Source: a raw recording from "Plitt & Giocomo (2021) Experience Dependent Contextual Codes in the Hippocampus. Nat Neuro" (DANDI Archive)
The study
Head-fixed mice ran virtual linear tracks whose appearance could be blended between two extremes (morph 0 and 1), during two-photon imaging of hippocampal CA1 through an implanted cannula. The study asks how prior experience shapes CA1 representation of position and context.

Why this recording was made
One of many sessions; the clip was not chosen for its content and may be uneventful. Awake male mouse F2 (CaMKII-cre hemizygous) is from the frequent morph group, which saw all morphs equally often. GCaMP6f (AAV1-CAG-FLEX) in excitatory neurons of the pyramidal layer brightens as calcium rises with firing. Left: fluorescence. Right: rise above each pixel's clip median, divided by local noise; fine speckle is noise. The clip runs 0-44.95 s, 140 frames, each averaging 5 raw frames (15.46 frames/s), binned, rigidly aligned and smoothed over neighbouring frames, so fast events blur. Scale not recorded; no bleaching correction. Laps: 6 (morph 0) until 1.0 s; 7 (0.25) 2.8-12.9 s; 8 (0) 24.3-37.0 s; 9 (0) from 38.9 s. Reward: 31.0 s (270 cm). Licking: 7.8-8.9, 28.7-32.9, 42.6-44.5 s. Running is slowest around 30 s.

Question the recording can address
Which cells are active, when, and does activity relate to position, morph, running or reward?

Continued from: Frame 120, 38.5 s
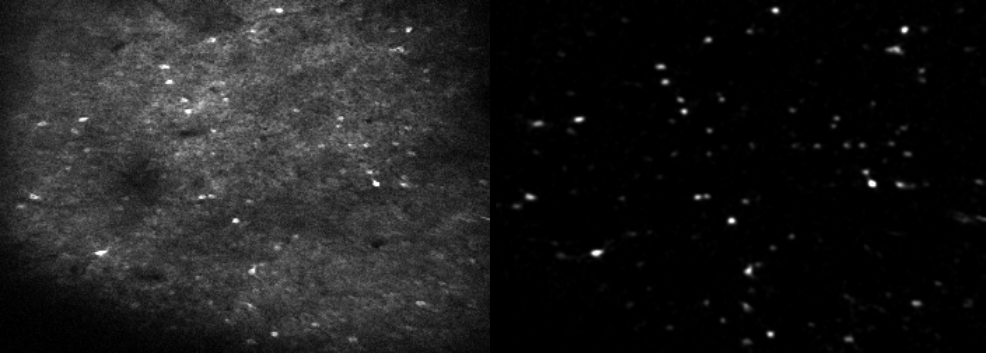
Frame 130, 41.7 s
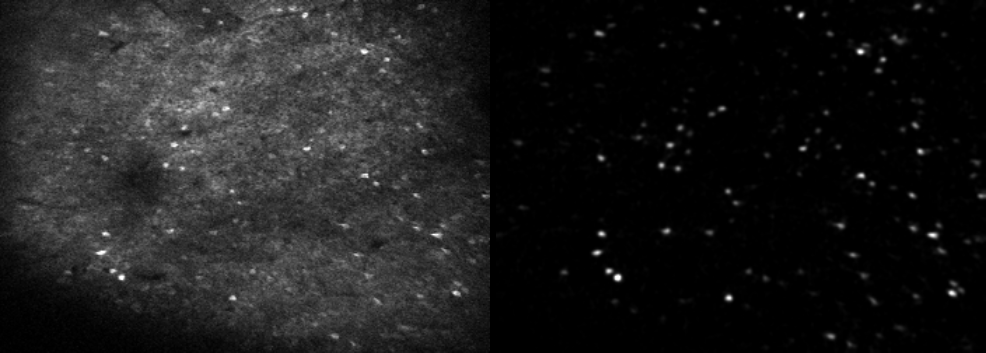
CA1 clears most of its between-lap activity and recruits new cells over the first 2.8 s of lap 9, before licking (42.6 s) or any reward, so neither explains them. In the close-up, the soma strongest at 38.5 s stays bright until 40.1 s, over a second into the lap, then dims; it probably kept firing across the lap start rather than only carrying leftover calcium.

Newcomers stagger. Two close-up somata climb by 39.5 s, a loose cluster assembles by 40.1-40.7 s, and two others become strong only by 41.7 s. Across the layer, a soma absent at 40.1 s is intense by 40.7 s, and two neighbours stand out by 41.7 s beside a long-active cell.

More cells seem active by 40.7 s, as early in lap 8, but they are mostly different cells. Of about 60 active in the first two seconds of lap 9, only three were active early in lap 8, where chance predicts about five. The test proposed at 25.9 s therefore gives no support for a repeated start-of-track set. By 41.7 s, however, near 160 cm, two strong cells fire that had peaked on lap 8 at about 150-180 cm (27.2 and 27.8 s). They are candidates for place cells, though time since lap start and distance run are also similar on the two laps.

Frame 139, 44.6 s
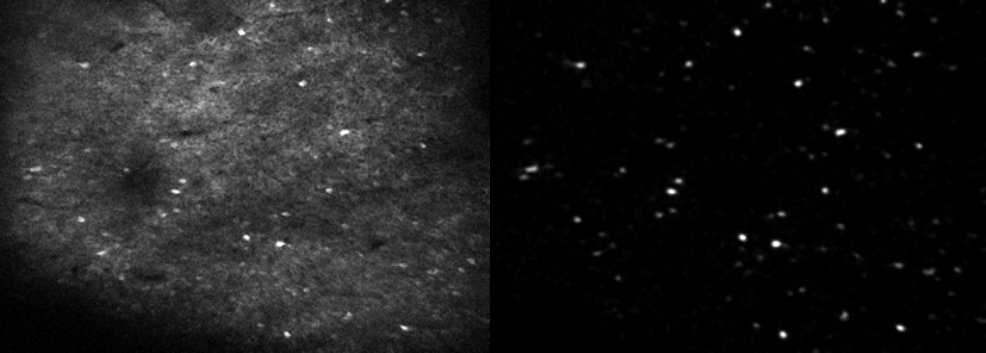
CA1 replaces most of its active set again as the mouse licks on lap 9 (42.6-44.5 s), and the rises are spread across the bout. In the close-up, one soma climbs between 42.0 and 42.7 s and stays intense to 44.6 s, so it probably keeps firing. Its rise begins just before the first lick, making it a candidate anticipation-related cell. An adjoining pair appears by 43.3 s and fades by 44.6 s. Two more start faintly at 43.7 s and end strong, while two others become intense only by 44.6 s. A single lick-onset trigger therefore cannot explain them all, and no reward is recorded this lap.

A minority of cells return. Eight active at 27.5-29.2 s on lap 8 are active again at 41.7-43.4 s, about twice the chance number, several peaking within about 20 cm of their earlier position. The population patterns match best at 28.5 and 42.7 s, near 200 cm on both laps. Some peak before licking on both, so they do not need it. Position fits, but licking began at almost the same place and time since lap start was similar, so these remain confounded. Hardly any of these cells were active at the same position on lap 7 (morph 0.25, no licking there).

By 44.6 s fewer weak cells remain, leaving a sparser set with several strong members, much as in lap 8's lick period. The mouse had slowed from about 48 to 31 cm/s, which could contribute.

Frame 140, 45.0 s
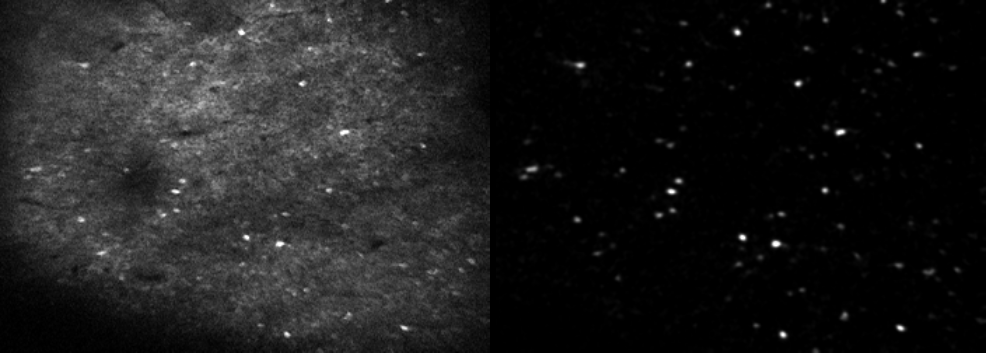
CA1 keeps essentially the same active set over this last third of a second, just after licking stops at 44.5 s. The strongest somata, including three in the close-up, stay bright. They are probably still firing or only just past their last burst, because GCaMP6f decay and frame smoothing would hide a stop this recent. The end of licking therefore brings no immediate visible change, but the interval is too short to show whether any cell depends on it.

The small differences are graded and go both ways: two neighbouring somata below a bright one strengthen slightly, while a cell on the other side of the close-up and a faint pair dim. These may be the start of another staggered handover, but they are close to frame-to-frame variation.

The recording thus ends mid-lap with a sparse active set. It shows continual turnover without a population-wide response to licking or reward, but not which variable drives each cell.

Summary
CA1 pyramidal cells combine CA3 and entorhinal input under local inhibition, so few fire strongly at once. Firing admits calcium, which GCaMP6f reports with a fast rise and slower fall. Throughout the clip, sparse activity, usually about 30 clearly active somata, passed between scattered cells in bouts usually lasting a second or two. Turnover ran through lap 7 (2.8-12.9 s), where unrewarded licking produced no common onset, and through the gap that followed, with new sets until 24.3 s while the mouse kept running. Lap 8 began with staggered recruitment, mostly 0.6-1.5 s after its start. Reward at 31.0 s evoked no population burst; with the mouse nearly halted, recruitment almost stopped at 32.0-32.7 s and the active set halved. It recovered by 35.2 s, then thinned again at 36.5-36.9 s despite fast running. Lap 9 also opened with staggered recruitment and became sparser during licking. Successive place fields could explain much within-lap turnover, but gap turnover needs another driver, such as time, distance run or gap visuals.

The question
Partly. The movie shows when cells are active, and argues against licking or reward as a population-wide trigger, because onsets were spread across licking and fell after reward. Speed alone is a poor guide: the number of active cells did not follow it (correlation near zero in 2 s bins). Position has modest support. On laps 8 and 9, both morph 0, a minority of cells fired again at about 150-215 cm, matching best near 200 cm (28.5 and 42.7 s), some before licking began. Start-of-track cells did not return. Time since lap start, distance and lick onset were similar on those laps, so position is not isolated. A few end-of-lap-6 cells also reappeared as lap 8 ended. Lap 7 (morph 0.25) shared hardly any of either set, which could reflect morph, the absence of licking near 200 cm, or lap-to-lap variability; one lap cannot decide.

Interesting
First, gap turnover was as sustained as on-track turnover (12.9-24.3 s), with similar numbers of newcomers, while the mouse ran at roughly 35-50 cm/s. It could be a sequence organised by time or distance, both known in hippocampus (PMC10712950), or by gap visuals. Cells from just after lap 7 did not return above chance after lap 8, but that gap was short. Align cells across many gaps of different durations, with the screen dark and running recorded.

Second, close neighbours sometimes took turns (7.4-9.4 s) and sometimes brightened together (10.0-10.7 s). Over the whole clip, cells one to two soma widths apart were only marginally more correlated than distant ones (about 0.03 against zero), and touching cells can mix signals, so chance overlap is the likeliest reading. Place fields of CA1 neighbours were also no more alike than those of distant cells in freely moving mice (PMC12933062). Segment cells, remove neuropil contamination, and compare correlations by distance with time-shuffled data.

Third, recruitment nearly stopped after reward, when the mouse had moved only from 270 to 284 cm between 32 and 34 s. Stalled position is a plausible cause, and newcomers also fell during reward stops in other clips of the dataset; reward consumption or altered inhibition might add. But the similar thinning at 36.5-36.9 s, during fast running, needs another explanation. My confidence is low from one rewarded lap. Compare rewarded and unrewarded stops at matched speed, using deconvolved activity, and image interneurons too.

